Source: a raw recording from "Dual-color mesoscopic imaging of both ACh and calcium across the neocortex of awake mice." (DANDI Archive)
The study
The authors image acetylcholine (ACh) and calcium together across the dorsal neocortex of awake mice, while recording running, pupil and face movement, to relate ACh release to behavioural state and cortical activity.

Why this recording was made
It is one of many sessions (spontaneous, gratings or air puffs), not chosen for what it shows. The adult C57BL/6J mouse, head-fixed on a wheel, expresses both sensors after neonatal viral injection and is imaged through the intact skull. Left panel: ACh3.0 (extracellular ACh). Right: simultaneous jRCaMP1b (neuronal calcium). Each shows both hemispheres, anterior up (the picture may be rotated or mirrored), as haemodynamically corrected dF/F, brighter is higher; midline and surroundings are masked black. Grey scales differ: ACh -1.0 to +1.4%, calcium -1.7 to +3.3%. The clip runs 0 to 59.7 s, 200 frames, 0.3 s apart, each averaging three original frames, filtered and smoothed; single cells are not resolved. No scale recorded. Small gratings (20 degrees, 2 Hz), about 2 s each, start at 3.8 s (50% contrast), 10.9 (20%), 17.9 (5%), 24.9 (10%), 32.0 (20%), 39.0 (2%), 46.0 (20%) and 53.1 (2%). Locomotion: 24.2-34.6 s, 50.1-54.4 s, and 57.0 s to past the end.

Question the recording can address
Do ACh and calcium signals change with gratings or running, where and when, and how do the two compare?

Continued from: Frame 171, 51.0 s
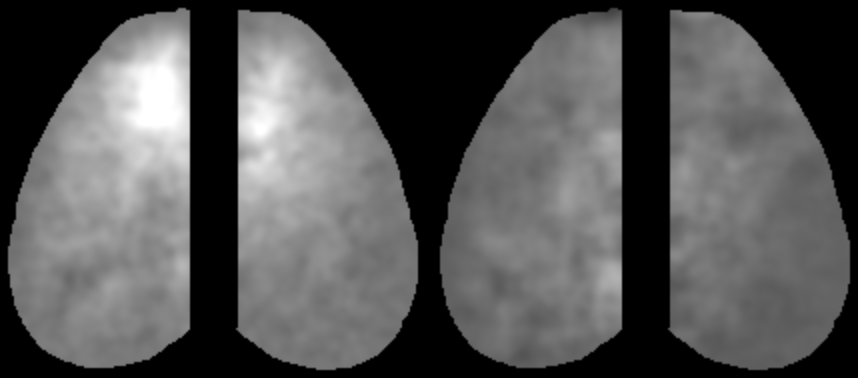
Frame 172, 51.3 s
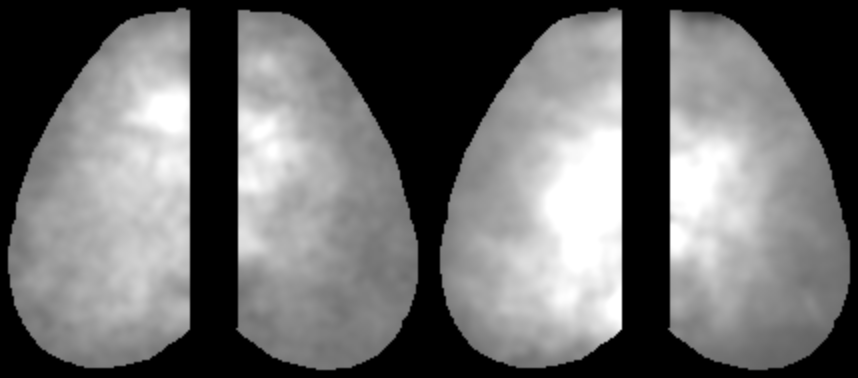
Cortical neurons across medial cortex become strongly active together about 1.2 s into the second run. Within 0.3 s, calcium climbs from modest levels to the top of the scale, about +3%, from the back of medial frontal cortex through medial parietal and probably retrosplenial areas. The rise occurs in both hemispheres but is wider in one, where posterior cortex also reaches about +2.4%; lateral cortex rises less. Hindlimb and trunk areas probably lie within this zone, so sensory and motor signals from running are a plausible drive, although so abrupt a jump may include brain movement.

ACh had already jumped frontally at 50.7 s and peaked at 51.0 s, so here it leads calcium by about half a second, unlike at the end of the first run. The frontal ACh peak now shrinks while ACh rises farther back, mainly in the hemisphere with more calcium. Cholinergic axons there may be recruited later, but the strongest ACh still lies ahead of most of the calcium peak.

No grating is on, so running alone can raise calcium this much, in posterior cortex as well as along the midline, which supports reading the burst at the first run's onset in the same way.

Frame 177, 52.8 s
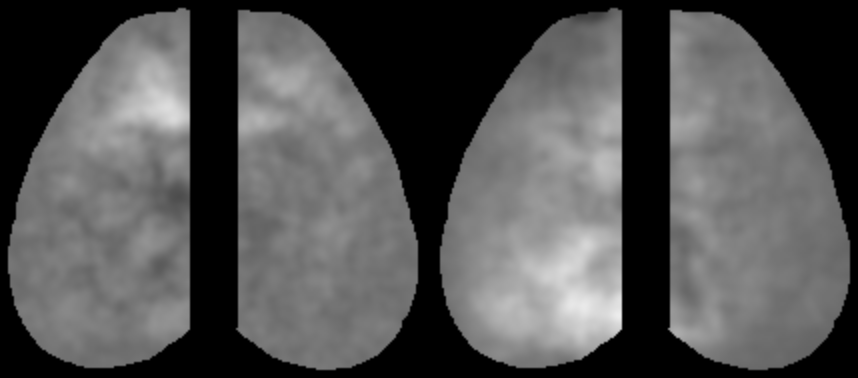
Running-related activity now separates into a strong medial burst and a longer posterior component while the mouse keeps running. Medial calcium stays at the scale top until 51.6 s, then falls by about 70 to 75% within 0.6 s in both hemispheres. jRCaMP1b signals halve in about 0.5 s after a stimulus ends in mouse visual cortex (PMC4846379), so this fall is somewhat faster than the indicator alone predicts: firing probably stopped abruptly, with some movement or blood signal possibly added. Posterior and medial posterior calcium in one hemisphere, probably visual and retrosplenial cortex, stays near +2.6% until 51.9 s and is still +1.8% at 52.8 s, when a weaker medial rise has also returned. Because the 2% grating starts only at 53.1 s, running alone can sustain such activity.

Cholinergic tone divides too. ACh behind frontal cortex is highest at 51.6 s, then falls to or slightly below baseline by 52.8 s, whereas medial frontal ACh weakens but persists, more strongly in one hemisphere. As in the first run, basal forebrain axons supplying frontal cortex probably keep firing after the wider release ends, while the calcium that remains highest is posterior.

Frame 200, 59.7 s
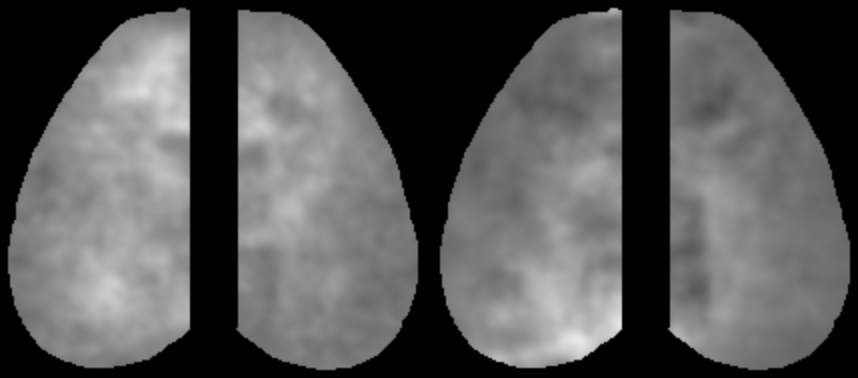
Running again sets both systems: cholinergic tone and cortical activity stay raised to near the end of the second run, sink afterwards, then surge at the third. Calcium comes in bursts. It has dipped in posterior cortex when the 2% grating starts at 53.1 s, then peaks there in one hemisphere at 53.7 s, about +2.5%, with weaker rises along medial and lateral cortex and strong medial frontal ACh. By 54.6 s, with the grating still on but running over, the burst has gone. So faint a grating, and bursts of equal size earlier in this run without one, make running the likelier cause, though the timing cannot exclude vision. A smaller posterior rise returns at 55.2 s, after both have ended.

By 56.4 s calcium is low across most of dorsal cortex, deepest posteriorly in one hemisphere, whereas ACh falls only slightly, mainly in frontal cortex of that hemisphere. Calcium again drops further after running, probably through lost movement drive or residual blood signal.

By 57.3 s, 0.3 s into the third run, ACh makes its broadest rise yet, together with medial and posterior calcium. Basal forebrain groups probably fire together, though brain movement may contribute. By 58.5 s, still running, ACh has shrunk to medial frontal foci. At 59.7 s ACh is modestly and more widely raised, while calcium is highest in posterior cortex of one hemisphere, most of all at its edge.

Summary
Basal forebrain axons release ACh across the dorsal cortex according to behavioural state, while local and thalamic inputs drive the calcium activity of cortical neurons. At rest, medial frontal ACh was usually low (0.0, 22.5 s), interrupted by pulses lasting about a second or less (2.7, 14.1, 41.1, 45.0 s; smaller at 5.1, 10.8, 47.4 s) that probably reflect synchronous cholinergic firing during brief arousal. Calcium rose across much of the cortex with each pulse, returning to or a little above baseline.

As running began at 24.2 s, ACh rose mainly in frontal cortex, after a broad rise at 23.7 s, and stayed raised there, with fluctuations, until running stopped at 34.6 s. Calcium surged with the run (25.5, 27.3, 30.0 s) and fell from 33.3 s as the wheel slowed. Frontal ACh followed, reached about -1% by 35.7 s and stayed low until 41.1 s. The second run brought a frontal ACh peak (51.0 s), a medial calcium burst (51.3 s) and longer posterior calcium activity in one hemisphere. Both signals later sank, and the third run began with the broadest ACh rise (57.3 s). At 59.7 s ACh is modestly raised over frontal and some posterior cortex, while calcium is highest in posterior cortex of one hemisphere.

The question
The movie answers this partly. Running is accompanied by rises in both signals: ACh most in medial frontal cortex (24.6, 34.5, 51.0 s; median about -0.4% at rest and +0.5% when running), calcium most in medial and posterior cortex (25.5, 51.3, 52.8 s). Both fall after running (35.7, 56.4 s). Their timing is closely shared: within the same area they correlate at about 0.77 in medial frontal, medial parietal and posterior cortex (about 0.6 to 0.8 at rest), at no lag beyond a 0.3 s frame. Their maps differ. Part of this coupling could be residual blood or movement signal common to both. Since resting ACh pulses approach running peaks in size, persistence distinguishes running better than amplitude.

Gratings evoke no convincing response. Posterior calcium rose during the 50% grating at rest (5.1 s), but with a frontal ACh pulse, and the burst at 25.5 s began before its grating and matches run onsets of this mouse in a session without gratings. Averaged over the eight gratings, posterior calcium changed no more than at random times. The same measure found no reliable response in clips of two other mice that included 100% contrast, so it is insensitive and a small response remains possible.

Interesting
1. Frontal ACh pulses occur without running, with a cortex-wide calcium rise. They could mark facial twitches or brief arousals, which raise ACh most in prefrontal cortex in other mice (PMC13251989). Moderately sure of the pulses, less of their source: some reverse very fast, and 3 s pupil averages show no clear dilation with them. Test: align them to frame-by-frame pupil and face recordings, image cholinergic axons, and repeat with a ligand-insensitive sensor.

2. Around running, calcium and frontal ACh separate in time. ACh jumped about half a second before the medial calcium burst of the second run (50.7, 51.3 s), and calcium fell a second or more before ACh at the end of the first (33.3, 35.1 s). Resting pulses show no consistent order: both signals fall together to within a frame, and only the deepest ACh low may come later. Neurons may follow movement closely while cholinergic tone outlasts it, but slow sensor switch-off could mimic part of this. Low to moderate confidence; calcium also fell before ACh at some run ends in other sessions. Test: align many run onsets and offsets, compare haemodynamic signals, and silence cholinergic neurons.

3. Posterior swings are about twice as large in one hemisphere, in ACh as well as calcium, yet the two sides follow the same course (correlation above 0.9). The same side was larger in this mouse without gratings and with air puffs, but not in two other mice. Uneven sensor expression or optical access is therefore likelier than lateralised visual input. Sure of the asymmetry, fairly sure it is not visual. Test: compare baseline fluorescence between sides and stimulate each eye.

